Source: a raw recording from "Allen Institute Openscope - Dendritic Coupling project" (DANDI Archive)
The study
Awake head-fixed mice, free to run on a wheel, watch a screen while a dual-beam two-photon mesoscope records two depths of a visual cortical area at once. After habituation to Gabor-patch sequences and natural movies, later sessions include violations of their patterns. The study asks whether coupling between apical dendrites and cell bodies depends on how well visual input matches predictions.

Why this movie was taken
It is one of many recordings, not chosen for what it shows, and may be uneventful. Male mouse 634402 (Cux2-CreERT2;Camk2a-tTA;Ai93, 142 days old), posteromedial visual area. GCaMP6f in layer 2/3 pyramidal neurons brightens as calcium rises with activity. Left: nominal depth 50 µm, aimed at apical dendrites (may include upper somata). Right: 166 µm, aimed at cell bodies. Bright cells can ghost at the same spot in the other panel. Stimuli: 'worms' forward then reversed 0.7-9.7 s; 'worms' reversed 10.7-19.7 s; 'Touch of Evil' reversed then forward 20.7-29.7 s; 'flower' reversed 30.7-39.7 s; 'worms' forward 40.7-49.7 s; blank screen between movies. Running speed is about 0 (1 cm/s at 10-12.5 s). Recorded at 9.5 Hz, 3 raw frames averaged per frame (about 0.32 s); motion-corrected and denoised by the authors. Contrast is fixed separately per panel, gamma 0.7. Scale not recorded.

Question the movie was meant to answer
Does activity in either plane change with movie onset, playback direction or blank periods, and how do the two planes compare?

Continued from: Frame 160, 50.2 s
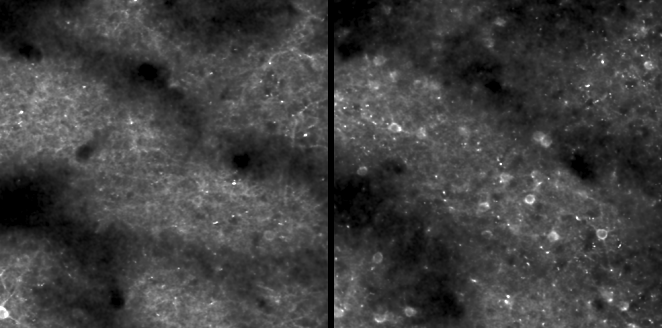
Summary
Layer 2/3 pyramidal cells integrate input from somatic and apical compartments; spikes and dendritic events admit calcium, which GCaMP6f reports before clearance restores baseline. Here firing was sparse and mostly staggered. The central cell burst near 5.7, 9.2, 10.7, 36.0 and 37.5 s. Its neighbour fired near 7.3 s and weakly at 27.1 s, each time with a third soma beside it. The cell with radiating dendrites discharged strongly around 13.3, 33.4 and 39.4 s, its thin dendrites rising and falling with its soma. A corner cell fired near 9.5 and 29.0 s, another near 20.5 and 21.8 s, an edge cell at 34.7 and 37.9 s, and a cell beside the central one at 42.0 and 43.5 s. Each burst typically rose within a second or so and decayed over about one to a few seconds. The apical felt had a steady background but many local process events, including 7.3, 11.2, 15.1, 17.4, 25.9, 26.5 and 42.0 s. The largest was a set of scattered processes active together from about 37.2 to past 41 s. Faint changes within about 3 s of a strong event are not interpretable, because denoising spreads each event that far.

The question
The movie answers partly. Neither plane shows a population-wide change at movie onset, offset or blank (for example 31.9 and 50.2 s); average brightness changes at these moments no more than at other times. Single cells sometimes fired soon after onset (20.8, 41.3 s), but others fired mid-movie (37.5 s), and bursts near offsets began beforehand. Direction is unresolved: all three discharges of one cell fell in reversed movies, but reversal times within two movies are unknown and repeats are few. The deep plane shows strong somatic bursts; the shallow plane shows local process events, mostly about a second long, and usually without deep signal beneath. Shallow rings matching bursting somata are about a fifth to a quarter as bright and are probably ghosts. No shallow process could be assigned to a deep soma, so coupling cannot be judged.

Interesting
1. The cell with radiating dendrites discharged three times in reversed movies and not during the final forward "worms". It might prefer reversed motion or particular scenes. Confidence is low, because reversed playback filled about half the recording. Many randomized forward and reversed repeats, with pupil and running as covariates, would test this.

2. The central cell fired pairs about 1.5 s apart twice (9.2 and 10.7 s; 36.0 and 37.5 s), as did a cell beside it (42.0 and 43.5 s), but an edge cell's pair was 3.2 s apart. Intrinsic recovery, slow network fluctuation or scene timing could set the interval. The pairs are clear, but a common interval is speculative. Interval statistics from long recordings in blank and movie conditions, plus cell-attached recording, would separate these causes.

3. Scattered shallow processes stayed active together for over three seconds (about 37.2–41 s) without matching deep signal, and several had also brightened together near 25.6 s. One neuron's tuft, an axonal arbor or shared input could do this. In layer 5 cells of visual cortex, tuft events are usually widespread and highly coupled to the soma [PMC6974354], so the parent soma may simply lie outside the imaged plane. Real activity is likely, but the source is unknown. Sparse labelling with traced, simultaneously imaged branches and somata would identify it.

